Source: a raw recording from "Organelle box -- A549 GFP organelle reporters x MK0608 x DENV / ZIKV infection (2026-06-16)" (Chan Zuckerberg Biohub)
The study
Live A549 human lung adenocarcinoma cells carry one GFP organelle marker and one mCherry virus reporter. Wells combine MK-0608, an inhibitor of viral genome replication, or DMSO vehicle with infection or no infection. With this marker there are four conditions: uninfected or Zika virus, each with DMSO or MK-0608.

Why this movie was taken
It is one of 16 fields of Zika virus plus 30 uM MK-0608, all from one well, so not independent replicates; fields may overlap. Top left: GFP-SEC61B (endoplasmic reticulum), a maximum projection that may not span the cells' depth. Top right: label-free phase, one plane. Bottom left: mCherry pAL17, a ZIKV translocation sensor; from general knowledge, such sensors are ER-anchored and move to the nucleus when cut by viral protease. Bottom right: merge, GFP green, mCherry magenta. Spinning disk, 0.353 µm per pixel, gamma 0.7, fixed contrast; bright parts can saturate. Four frames, at 0, 6, 12 and 18 h after the first; filming began a few hours after virus was added, dose not given. Cells can move, divide or detach unseen between frames. Bleaching, drift and focus are uncorrected.

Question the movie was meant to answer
In Zika-exposed cells given MK-0608, do the distribution of the sensor, the ER marker or the cells themselves change over 18 h, and how does this compare with the other conditions?

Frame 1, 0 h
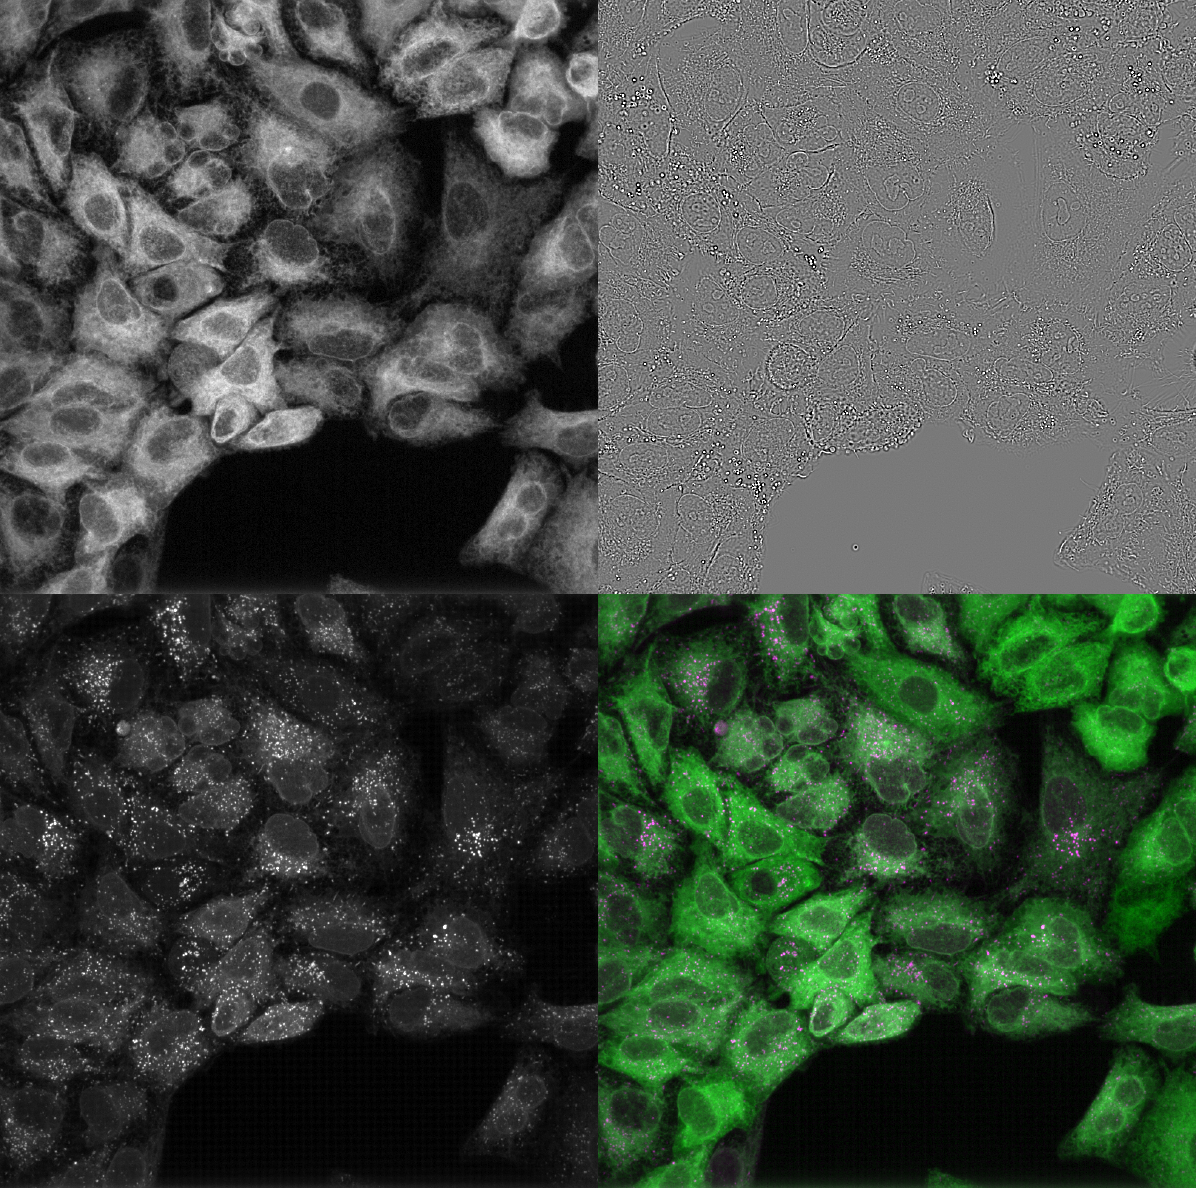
These A549 lung carcinoma cells carry two reporters of Zika's main workplace, the endoplasmic reticulum (ER). SEC61B, a subunit of the ER's protein-import channel, marks the ER network and the nuclear envelope continuous with it. Flaviviruses translate their polyprotein at this membrane, cut it partly with the viral NS2B-NS3 protease, and remodel the ER into replication compartments. The pAL17 sensor should stay ER-anchored until that protease frees its mCherry to enter the nucleus. MK-0608, a nucleoside analogue, is known to act on the viral polymerase around the onset of RNA synthesis rather than on entry or first-round translation (PMC4862633). The test is therefore whether blocking genome copying keeps protease too scarce to move the sensor.

A few hours after virus was added, the sensor looks uncleaved and the cells largely intact. SEC61B fills the cytoplasm as a fine mesh and outlines nuclei, some lobed or paired. In several cells, especially those with lobed nuclei, the mesh is already denser on one side of the nucleus; uninfected cells of this line show the same lobes and asymmetry, so neither is a sign of virus by itself. The sensor gives a faint cytoplasmic and nuclear-rim signal plus many bright, often juxtanuclear puncta, possibly mCherry persisting in lysosomes; nuclei show only dim haze and no clear accumulation. Both reporters vary between cells, probably through expression. Spread cells border an open gap. This baseline cannot yet separate drug block from early or absent infection.

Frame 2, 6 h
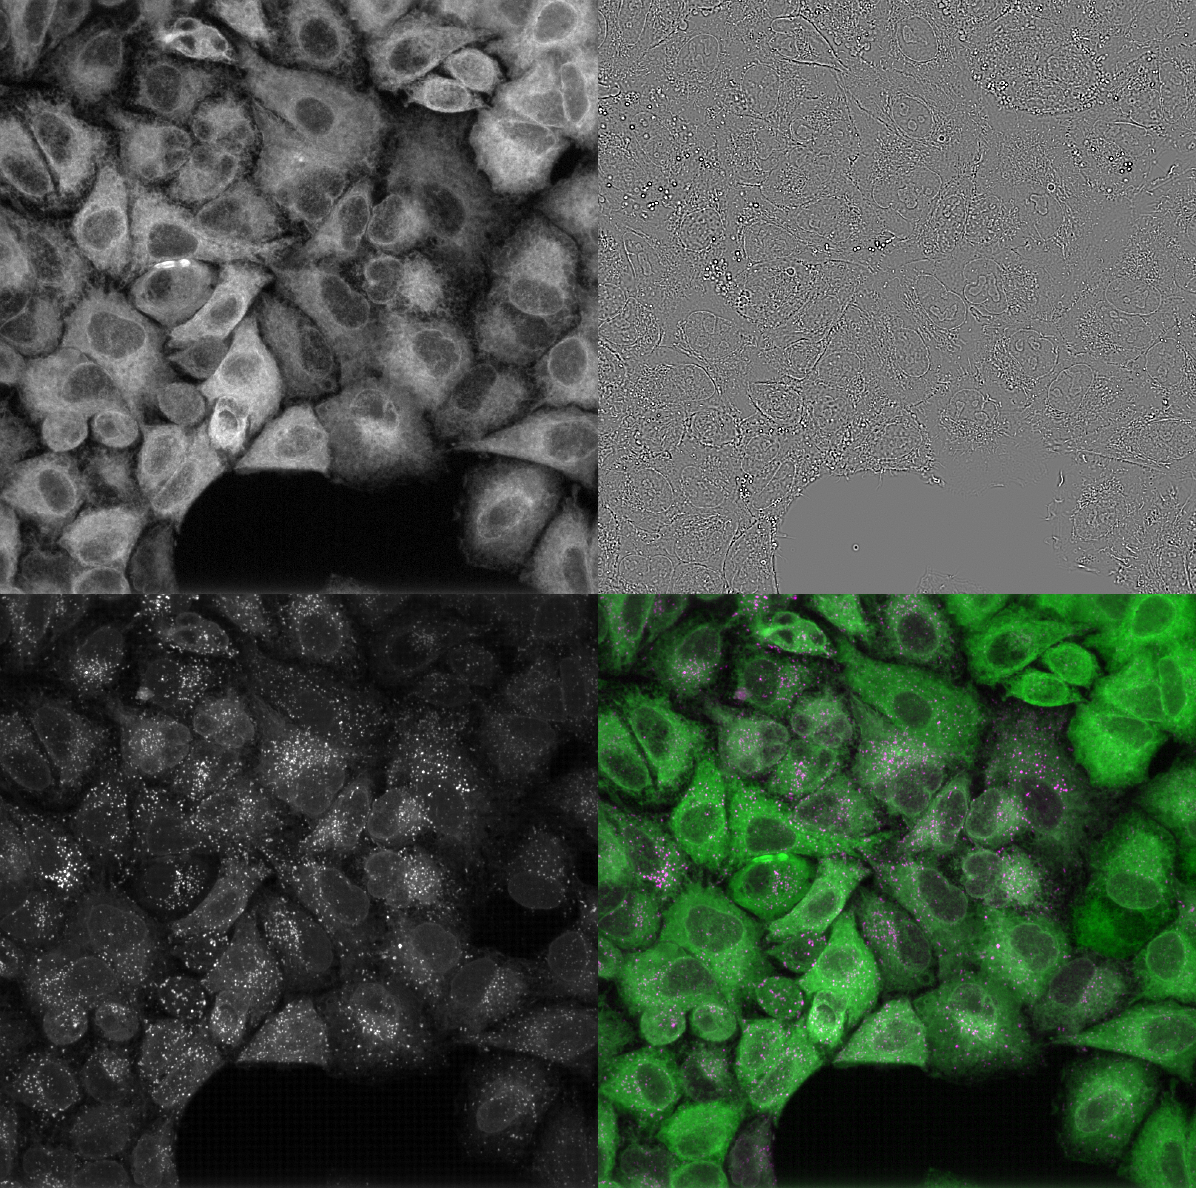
The sensor still looks ER-anchored after 6 h: mCherry remains in puncta, cytoplasm and nuclear rims, and no nucleus clearly outshines its cytoplasm. Viral protease has therefore not produced detectable cleavage. Two Zika fields from the vehicle well are slightly ahead at this time, each with several sensor-filled nuclei and more ER condensations, so infection has begun to show there while it remains silent here. This fits MK-0608 holding genome copying low, although this field alone would look the same if few cells were infected.

The cells remain motile and attached. They have rearranged and spread along the gap, and bare substrate has fallen from about 19% to 11% of the field. Small neighbouring cells, including a compact pair beside a larger cell where two cells stood before, are probably recent daughters, though no mitosis is captured.

SEC61B stays a mesh in most cells. A few cells, including one with a lobed nucleus and one at the gap edge, concentrate ER and sensor beside the nucleus. Such concentrations were present at 0 h, have not become more common, and occur in uninfected cells too, so thicker cytoplasm or normal ER clustering near the centrosome explains them without virus. One cell has a new, very bright SEC61B band along its border without matching sensor, perhaps stacked ER driven by the tagged protein; a single case says little about Zika.

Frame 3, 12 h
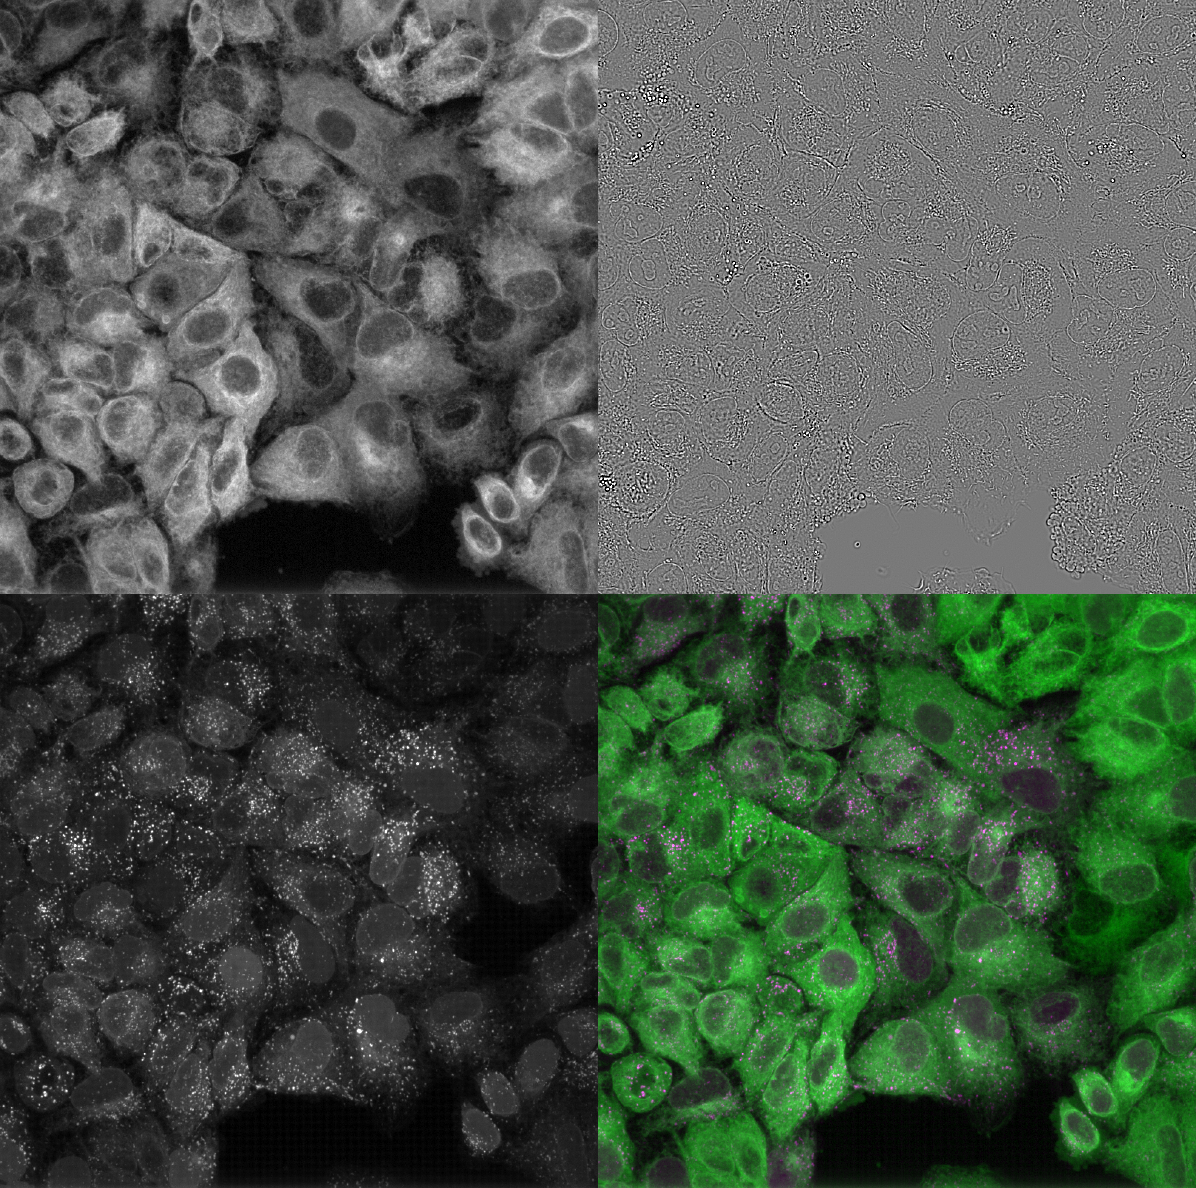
The sensor has begun to shift in some cells. About six nuclei now hold diffuse mCherry clearly above their surroundings and others equal their cytoplasm, including those of spread cells at the gap edge, a central cell and small cells on the gap's far side; at 6 h mCherry mainly outlined nuclear rims. This suggests pAL17 cleavage and nuclear entry of the freed mCherry. Uninfected fields at the same time, with or without MK-0608, lack this filling apart from at most one doubtful nucleus, so neither the drug nor imaging readily explains it; viral protease is the likely cause, made from incoming genomes or by replication escaping the drug. Cleavage is far behind the vehicle well, where about fifty nuclei per field are already filled. Many nuclei here remain dim, and puncta persist.

SEC61B does not share this nuclear filling, which argues against a simple change in cell thickness. Its juxtanuclear concentrations persist in the gap-edge and lobed-nucleus cells and a few small compact foci appear, one ring-like, but overall they are no commoner than at 0 h or in uninfected cells. Vehicle-treated Zika cells have more than four times as many, often large and solid. Bulk ER remodelling is therefore not yet evident here. The bright ER band is no longer present.

Cells advance into the gap on thin lamellae. Two compact, SEC61B-bright neighbours stand where one larger cell sat, probably its daughters, so the population still appears viable and proliferative.

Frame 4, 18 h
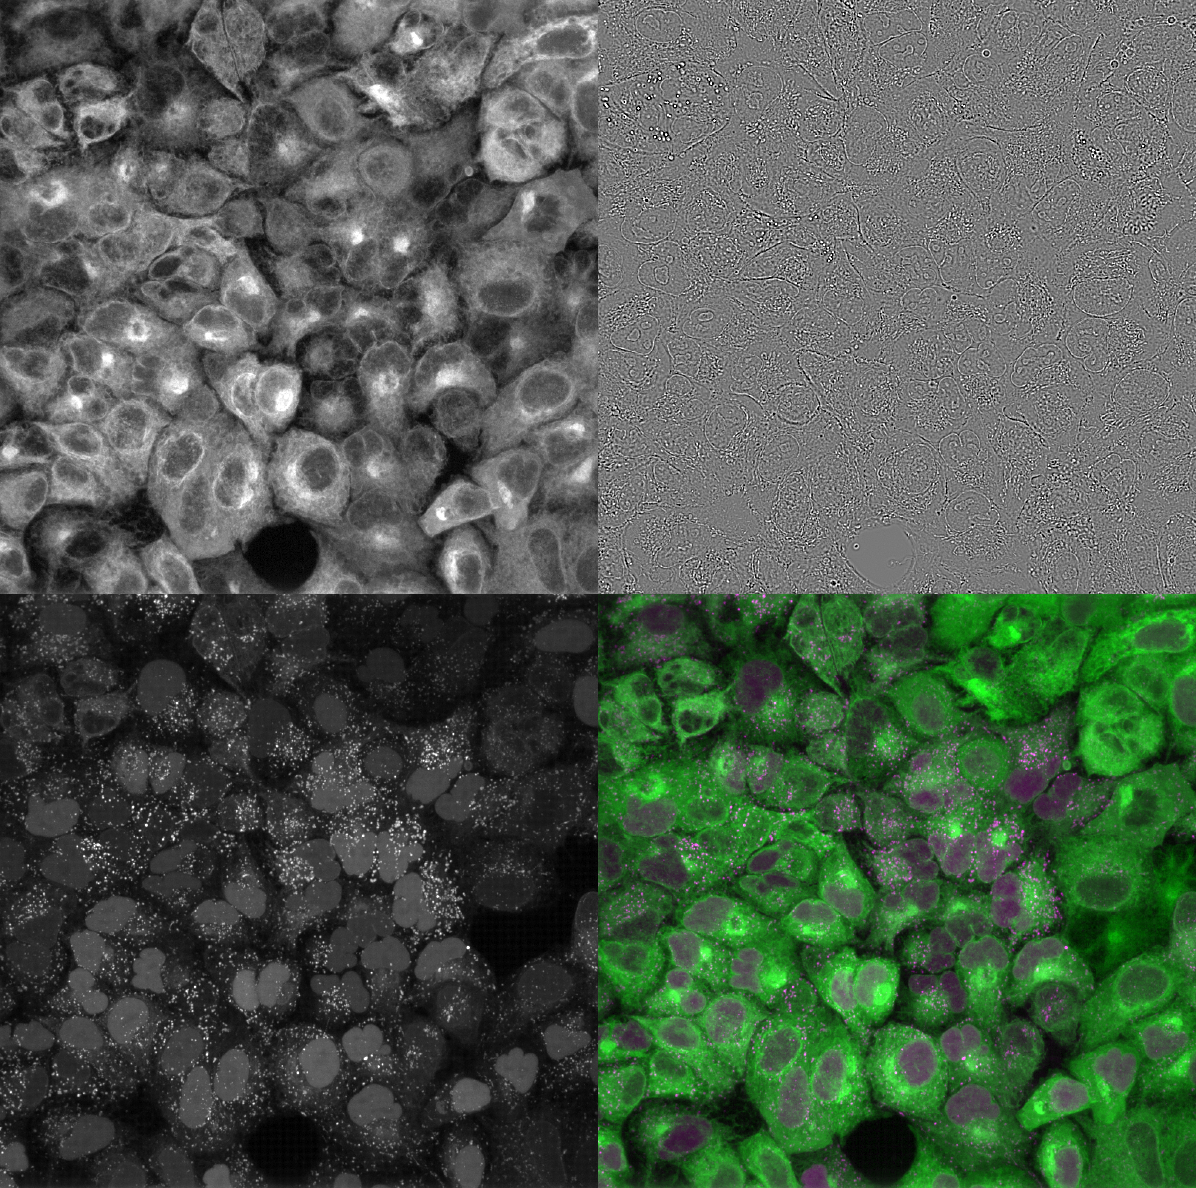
Zika protease now appears active across much of the sheet, so MK-0608 has not fully prevented infection from progressing here. Freed mCherry fills about forty nuclei, many of them dim at 12 h and now often above their cytoplasm, while puncta persist. SEC61B has condensed from a mesh into intense juxtanuclear masses, sometimes a ring around a dim core; their number has risen about fourfold since 12 h, and over half of the filled nuclei lie within about 4 µm of one. In other work, Zika concentrates ER carrying viral proteins and double-stranded RNA beside the nucleus (PMC10754076), and in A549 cells its replication vesicles gather on one side, at the centrosome (PMC13288479). A centrosomal position therefore does not argue against virus. Uninfected fields, with or without drug, show neither change at this time, which makes crowding, drug or imaging unlikely causes. Some nuclei bend or lobe around the masses, but lobed nuclei were common at 0 h and occur in uninfected cells, so the shape cannot be credited to the virus.

The drug has probably slowed infection. Nuclear filling and ER condensation here fall between those of vehicle-treated Zika cells at 6 and 12 h, and the ER masses cover less than half the area reached in vehicle by 12 h. The quiet first 6 h thus fits slowed replication as well as early infection.

Weakly sensor-expressing cells stay dim, so cleavage there is hard to judge; one nevertheless has a bright ER mass. Cells remain attached and have nearly closed the gap, leaving a round hole and about 1% bare substrate, whereas vehicle-treated Zika fields now contain rounded, fragmented cells and are losing cover.

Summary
Zika makes and processes its proteins at the endoplasmic reticulum (ER), where the pAL17 sensor is expected to be anchored until viral protease frees its mCherry to enter nuclei. MK-0608 should limit genome copying, and so later protease production, but not entry or first translation. At 0 and 6 h, SEC61B formed a mesh in most cells, and mCherry stayed in puncta, cytoplasm and nuclear rims, with no clear nuclear filling. A few cells had one-sided ER from the start, as uninfected cells do. By 12 h about six nuclei had filled with diffuse mCherry, suggesting cleavage, while most ER remained a mesh. By 18 h about forty were filled, and many cells had condensed SEC61B into bright juxtanuclear masses or rings. This pairing, absent from uninfected fields, fits active protease and viral ER remodelling despite the drug, but later and weaker than in vehicle. The cells stayed largely attached, moved and nearly closed the gap (bare substrate about 19% to 1%); small paired cells suggest division, though no mitosis was caught.

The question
Largely answered for the fields compared. With Zika plus MK-0608, sensor and ER both change, but late: clearly filled nuclei numbered about 0, 0, 6 and 39 at 0, 6, 12 and 18 h, and a second field of the well followed the same course (1, 2, 5, 32). In two Zika plus DMSO fields, filling began by 6 h (6 to 8 nuclei) and was widespread by 12 h (about 50), with larger and brighter ER masses; cells then rounded, fragmented and lost cover. One uninfected field with DMSO and one with MK-0608 kept the sensor in puncta, cytoplasm and rims and the ER as a mesh throughout. The changes are therefore probably caused by Zika, and 30 µM MK-0608 is associated with a delay of roughly 6 to 12 h and less cell damage, not a full block. In Vero cells the same compound nearly abolished viral antigen at 11 µM (PMC4862633), so cell type, dose, drug timing or protease from early translation may matter here. Each condition is a single well, dose is not given, and neither marker measures viral RNA or infectious virus.

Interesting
1. Sensor cleavage and ER condensation may not follow a fixed order. In this drug-treated field some nuclei fill at 12 h while ER masses are no commoner than at the start. In vehicle fields, ER masses have already at least doubled by 6 h, when only a few nuclei are filled. Partial polymerase inhibition might separate protease activity from bulk remodelling, or detection limits differ. Low to moderate confidence. Test by tracking cells every 15–30 minutes, then staining for NS3 and double-stranded RNA.

2. ER masses sit in the bends of lobed nuclei at 18 h, but lobes precede them and occur in uninfected cells. The masses may settle at the centrosomal side of an already bent nucleus rather than deform it. Other work disagrees on mechanism: clustering of replication vesicles needed microtubules in A549 cells (PMC13288479), while movement of Zika ER clusters in HeLa cells did not (PMC10754076). Low confidence about cause. Test with three-dimensional imaging of lamin, tubulin and a centrosome marker, and brief microtubule disruption.

3. Responses are uneven: some weakly sensor-expressing cells have bright ER masses but dim nuclear mCherry. Weak sensor expression is likely; ER remodelling without much cleavage is possible. Low confidence. Test by relating single-cell sensor level and nuclear-to-cytoplasmic ratio to viral RNA, with an uncleavable sensor as a control.

